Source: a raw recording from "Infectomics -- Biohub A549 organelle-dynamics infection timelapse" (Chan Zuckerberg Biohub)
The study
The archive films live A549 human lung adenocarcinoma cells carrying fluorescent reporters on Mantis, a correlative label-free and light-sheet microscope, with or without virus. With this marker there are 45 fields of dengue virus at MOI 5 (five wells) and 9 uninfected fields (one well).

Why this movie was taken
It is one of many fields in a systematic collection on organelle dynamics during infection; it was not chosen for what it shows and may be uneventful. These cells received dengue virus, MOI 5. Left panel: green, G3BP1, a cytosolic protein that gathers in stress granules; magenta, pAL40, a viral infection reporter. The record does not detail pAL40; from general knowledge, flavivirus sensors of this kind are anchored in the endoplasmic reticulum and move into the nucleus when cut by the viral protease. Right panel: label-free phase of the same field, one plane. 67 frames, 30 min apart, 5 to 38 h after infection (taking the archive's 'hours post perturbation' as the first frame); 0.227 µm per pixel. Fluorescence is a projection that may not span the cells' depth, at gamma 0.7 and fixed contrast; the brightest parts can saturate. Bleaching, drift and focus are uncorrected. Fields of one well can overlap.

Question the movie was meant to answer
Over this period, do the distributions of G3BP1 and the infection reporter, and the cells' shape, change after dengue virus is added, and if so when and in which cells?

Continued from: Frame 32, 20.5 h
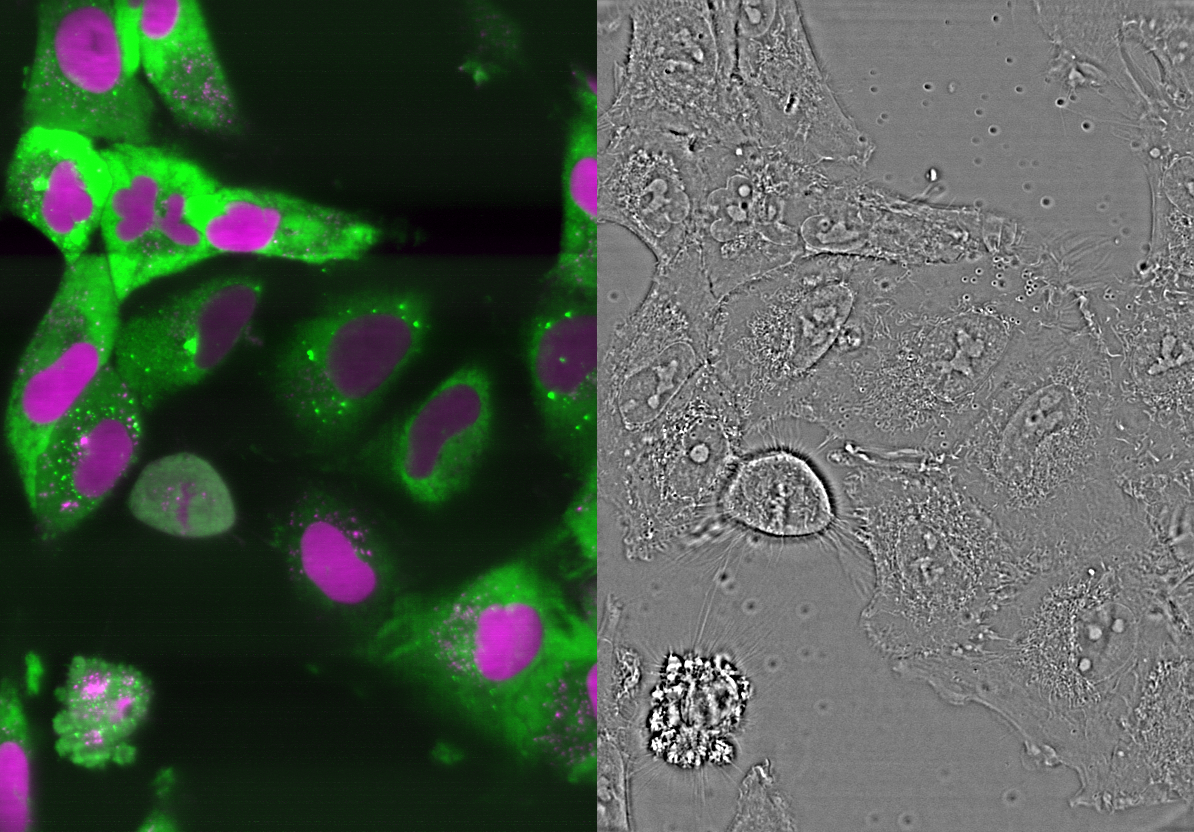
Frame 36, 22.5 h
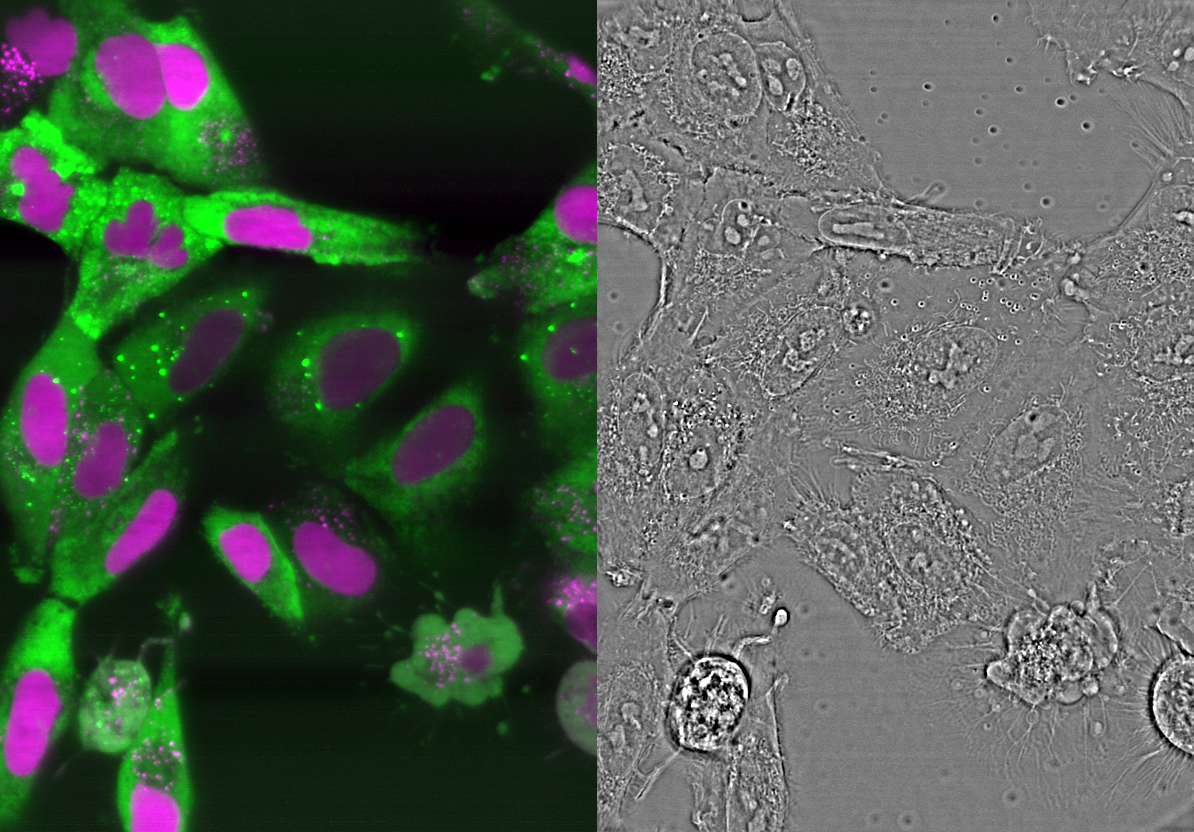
The lower-left cell is probably dying, while a second cell starts a similar collapse. The first partly smooths at 21.0 to 21.5 h but does not spread flat; its nuclear pAL40 fades into the cytosol, and it rounds by 22.0 h with a coarse interior. Retained G3BP1 argues against membrane rupture so far.

In the broad lower-right cell, a lens-shaped body filled with G3BP1 presses the nucleus into a crescent by 22.0 h; its origin is unclear. By 22.5 h the cell has collapsed on retraction fibres, with broad blebs, a shrunken nucleus and pAL40 mixed into cytosol. This fits nuclear leakage in early death better than mitosis, though viral causation is unproven. A rounded cell at the right edge could be mitotic.

The metaphase cell divided by 21.0 h, and both daughters refilled their nuclei with pAL40 and spread.

In the modest expresser, the large G3BP1 body gives way to scattered foci by 21.0 h, which persist. This favours a dynamic condensate over a fixed aggregate. The coarse-puncta cell loses many granules.

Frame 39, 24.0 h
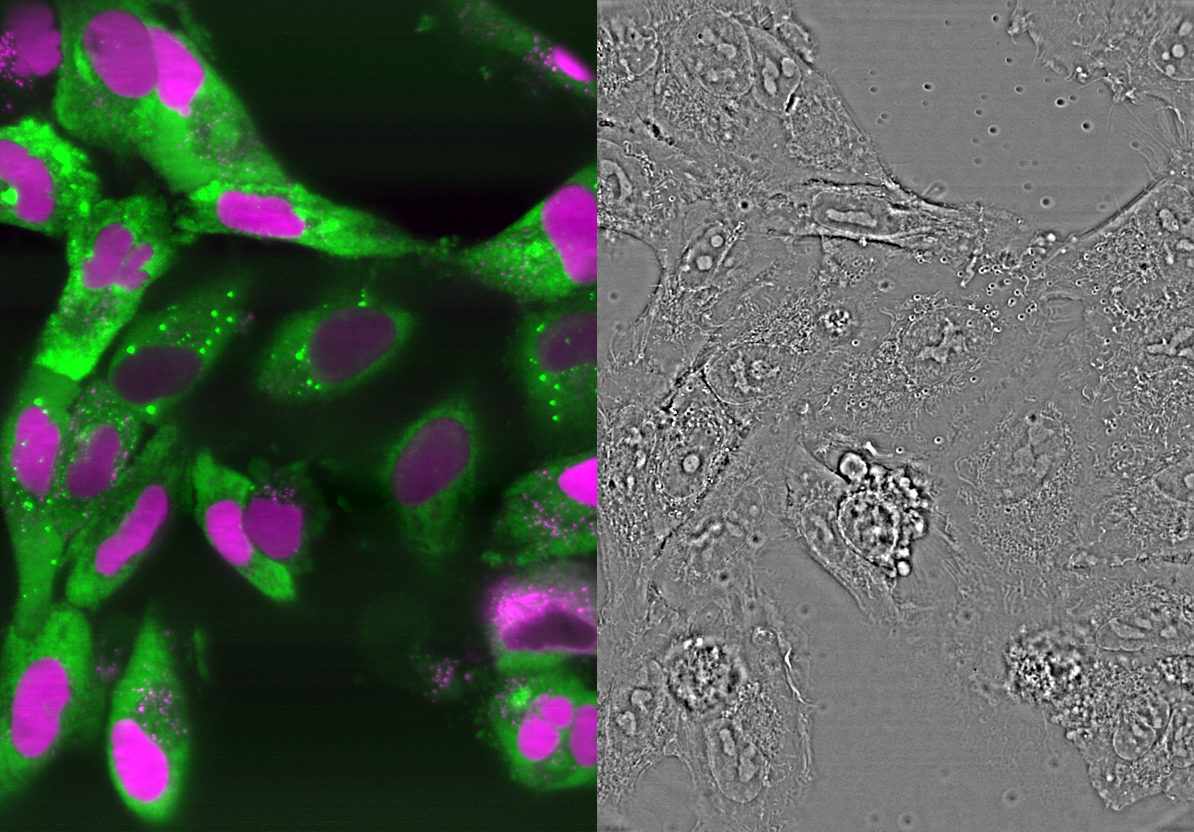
Two infected-well cells have now died by membrane rupture. The collapsed lower-right cell loses nearly all its G3BP1 and nuclear pAL40 between 22.5 and 23.0 h, and the rounded lower-left cell follows by 23.5 h. Soluble protein escapes from both while punctate pAL40 stays in the granular remains, so that pool is probably membrane-bound or aggregated. Lysis could follow apoptosis or be primary; viral causation is unproven.

A third cell, beside the small bright G3BP1 expresser, is flat at 23.5 h but contracted, blebbing and shrunken in its nucleus by 24.0 h. It still holds nuclear pAL40, so its fate is open.

The rounded right-edge cell probably exited mitosis: it blebs at 23.0 h, then by 23.5 h several pAL40-filled nuclear bodies appear in spreading cytoplasm. Above it, a cell with abundant cytoplasmic pAL40 keeps a darker nucleus, suggesting little cleavage.

Stress granules persist in the modest expresser and become more prominent in a right-edge cell, so some translational stalls outlast the earlier brief ones.

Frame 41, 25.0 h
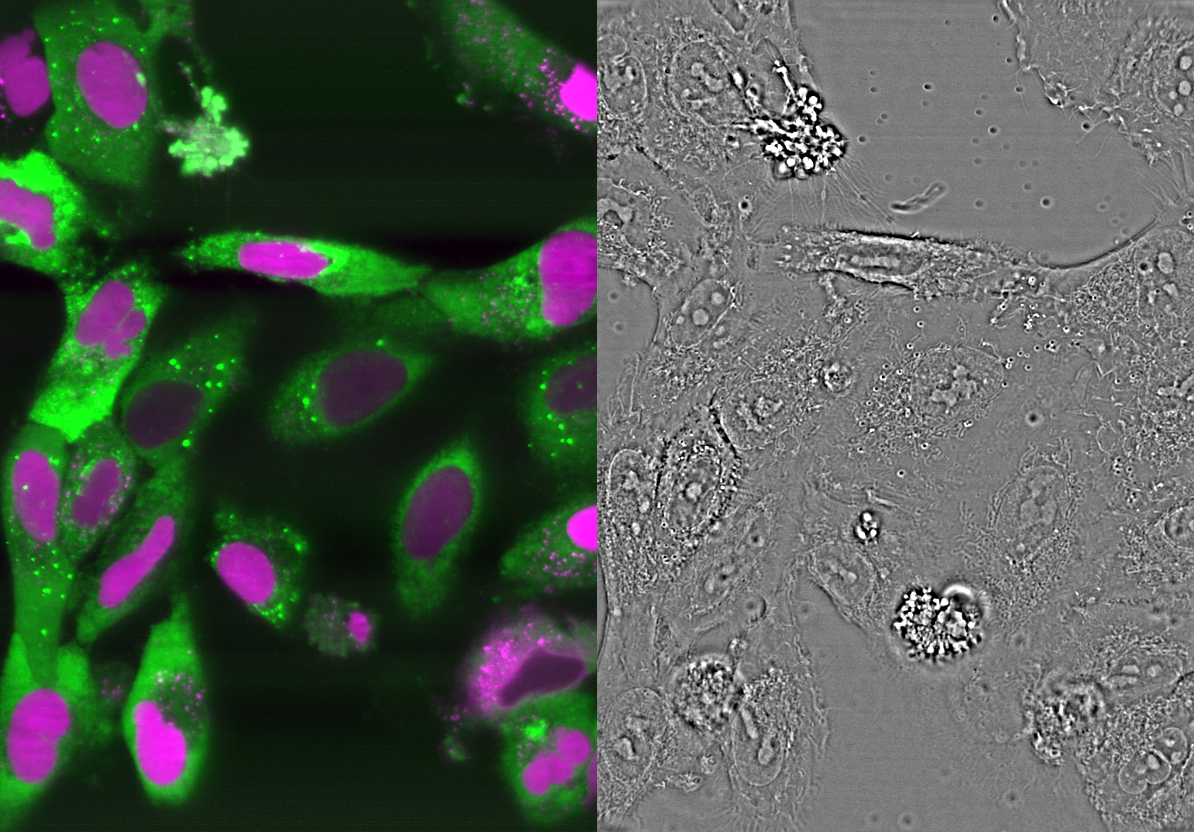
A third and a fourth cell have now collapsed, and both look more like apoptosis than immediate rupture. One is a daughter of the upper strong G3BP1 expresser: flat at 24.0 h with pAL40 in its nucleus, it had contracted onto retraction fibres by 24.5 h and was a cluster of G3BP1-filled blebs by 25.0 h. Its pAL40 has mixed with the G3BP1, with no distinct nucleus left, but retained fluorescence suggests its membrane still holds. The blebbing cell I left open has lost its nuclear outline and shrunk; by 25.0 h it keeps faint G3BP1 and one compact pAL40 body, probably condensed nuclear remains. Viral causation is still unproven.

The small bright expresser, just freed from that dying neighbour, makes new stress granules: its G3BP1 is diffuse at 24.5 h, then gathered in many peripheral foci at 25.0 h with dimmer cytosol. Foci also show in the cell beneath the collapsed daughter, though they may only have been uncovered. The modest expresser and its upper central neighbour keep theirs, consistent with sustained stalls.

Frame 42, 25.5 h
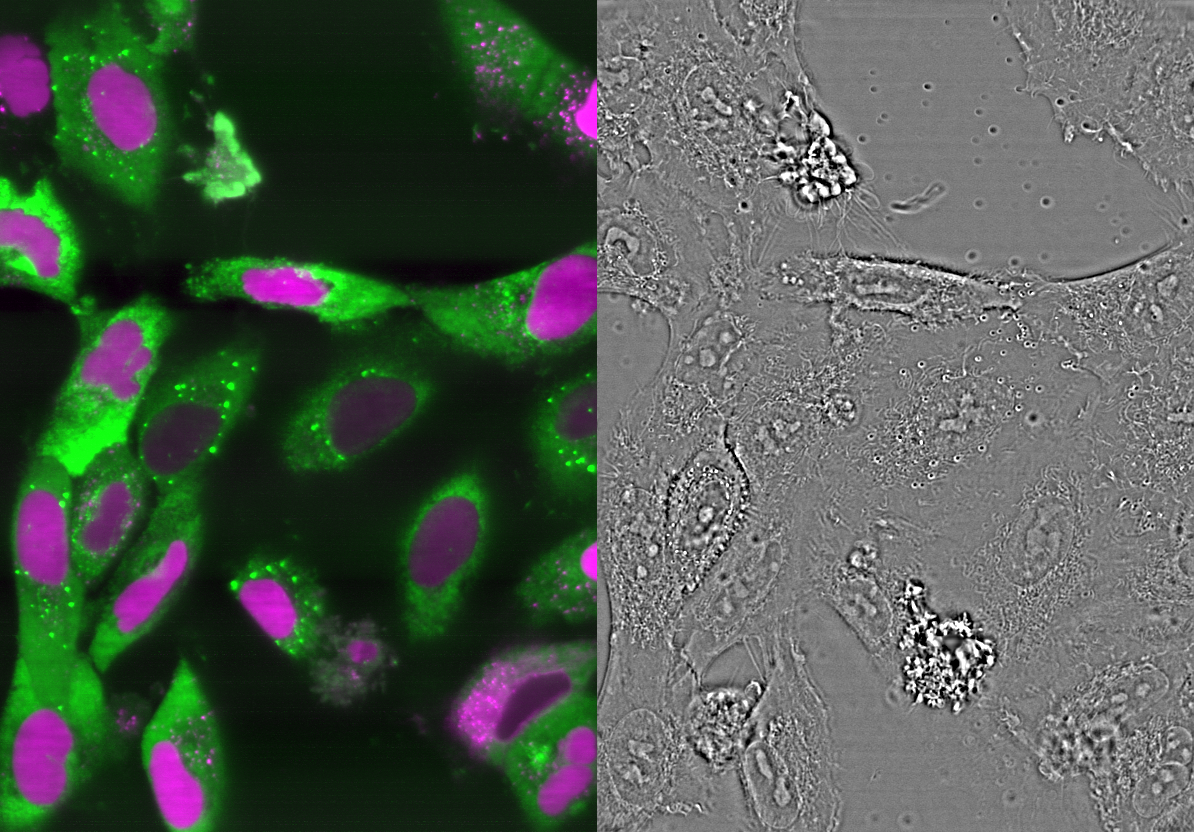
The two most recently collapsed cells are moving through death at different rates. The collapsed daughter compacts from a cluster of round blebs into a smaller, angular mass, yet keeps bright G3BP1 mixed with pAL40, so its membrane probably still retains soluble protein. Beside the small bright expresser, the older corpse's compact pAL40 body dims while its remains stay granular, consistent with slow loss of contents from condensed nuclear remains.

The small bright expresser keeps its new stress granules, now fewer and brighter in a contracted cell, perhaps through fusion. The cell beneath the collapsed daughter has foci all around its nucleus, including on the side away from the corpse, which favours real granules over ones merely uncovered. Its strong nuclear pAL40 contrasts with the modest expresser and its upper central neighbour, which hold granules with dim nuclei, so granules and reporter release remain uncoupled.

The slender bright cell's nucleus becomes ragged at one end, perhaps pressed by crowded organelles.

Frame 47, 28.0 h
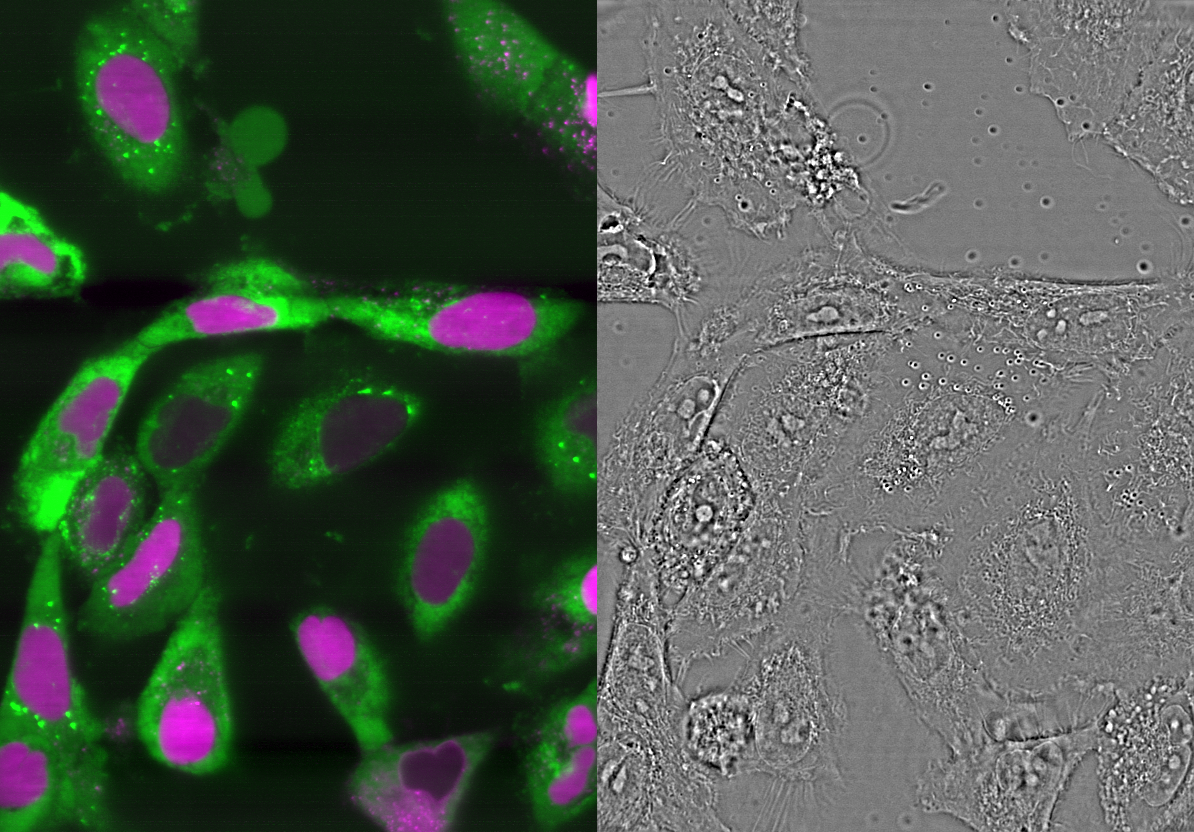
The small bright expresser has reversed its stress response and resumed spreading. It contracts onto retraction fibres and blebs at 26.0 to 27.0 h while its G3BP1 foci crowd around the nucleus, then the foci merge into a diffuse rim by 27.0 h and are gone by 27.5 h, leaving diffuse cytosolic G3BP1 in a cell stretched toward its lower neighbour by 28.0 h. Translation has probably restarted, although nuclear pAL40 stays strong, so a cell with likely protease activity can still clear granules. The corpse beside it has lost its reporters from view by 26.0 h; blurred refractile material above the cell suggests that it lifted off.

The modest expresser's granules fade at 28.0 h, while its upper central neighbour keeps foci along one side of the nucleus. The cell at the lower left gains foci as these others lose theirs.

The collapsed daughter is ballooning: smooth spheres swell from 27.0 h and are filled with increasingly dilute G3BP1 by 28.0 h. This suggests osmotic swelling in late, probably secondary, necrosis, with the sphere membranes still holding some protein.

The pAL40-rich lower-right cell migrates with its nucleus still dark and outlined by pAL40, giving no sign of cleavage. At the left edge, another strong expresser opens vacuoles that exclude G3BP1 beside its nucleus at 27.5 and 28.0 h, perhaps swollen ER or endosomes.

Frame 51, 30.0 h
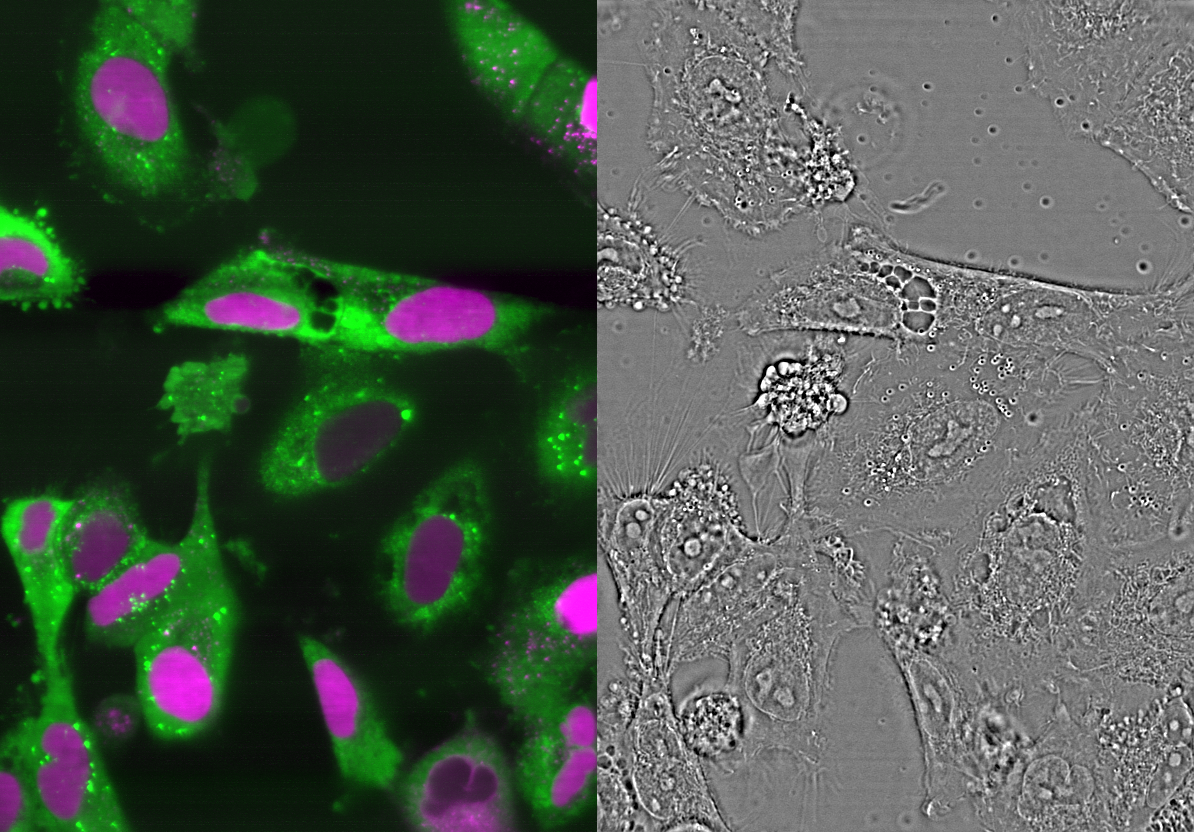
The modest G3BP1 expresser is probably dying after hours of stress granules. It is still spread at 28.5 h with a dim nucleus, then by 29.0 h is a shrunken, blebbed mass without a nuclear outline. Its remains hold G3BP1 foci that become sparser by 30.0 h, while retained diffuse G3BP1 argues against full rupture. Its earlier granule fading therefore need not have meant recovery. Strong nuclear pAL40 is evidently not required before collapse.

Vacuolation spreads to two more living cells just as the left-edge cell's vacuoles close, by 28.5 h. The new vacuoles also exclude both reporters: they appear by 28.5 h and enlarge between the upper pair of nuclei, and in the central-right cell they ring the nucleus by 29.0 h, then partly shrink. Swollen ER, as reported with Zika virus, or swollen endosomes could explain this; pAL40 does not outline them clearly.

The cell left of the small bright expresser gains peripheral G3BP1 foci by 30.0 h. The ballooned corpse loses more G3BP1, as leaking spheres would. The pAL40-rich cell's nucleus folds deeply but stays dark.

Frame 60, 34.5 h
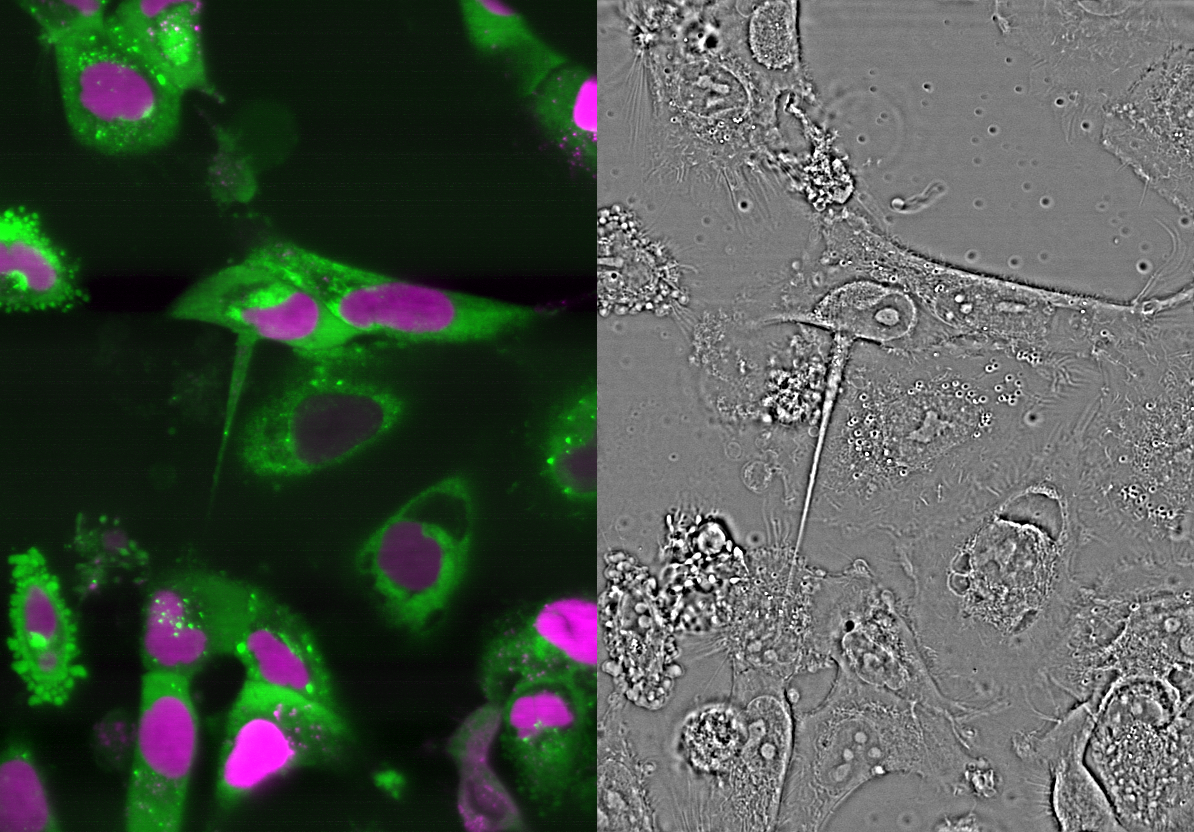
More cells are failing now, though outcomes still differ. Beside the bright, spindle-shaped lower-left cell, the dim-nucleus neighbour collapses between 31.5 and 32.0 h into granular remains that have lost nuclear pAL40 and hold only faint, fading G3BP1 blebs; this is probably death, with partial leakage. The spindle cell has contracted into a blebbing body by 31.0 h but keeps a distinct pAL40-filled nucleus through 34.5 h, so it is stressed rather than clearly dead. A compact G3BP1 body beside its nucleus from 33.0 h may be coalesced granules or thick, crowded cytosol. The modest expresser's corpse balloons by 31.5 h, then loses nearly all its G3BP1 by 33.0 h.

Stress granules remain reversible in living cells. The small bright expresser, which had cleared its first set, forms a second ring of G3BP1 foci from 32.5 h, and it still has some at 34.5 h beside strong nuclear pAL40. The central dim-nucleus cell's long-lived foci shrink between 33.0 and 34.5 h, leaving only small ones above its nucleus, while it stays spread.

Vacuoles prove reversible: those between the upper nuclei merge into a crescent by 31.0 h and vanish by 33.0 h, while the central-right cell builds a large one by 34.5 h. The pAL40-rich cell shrinks to a strip, its nucleus no longer distinct.

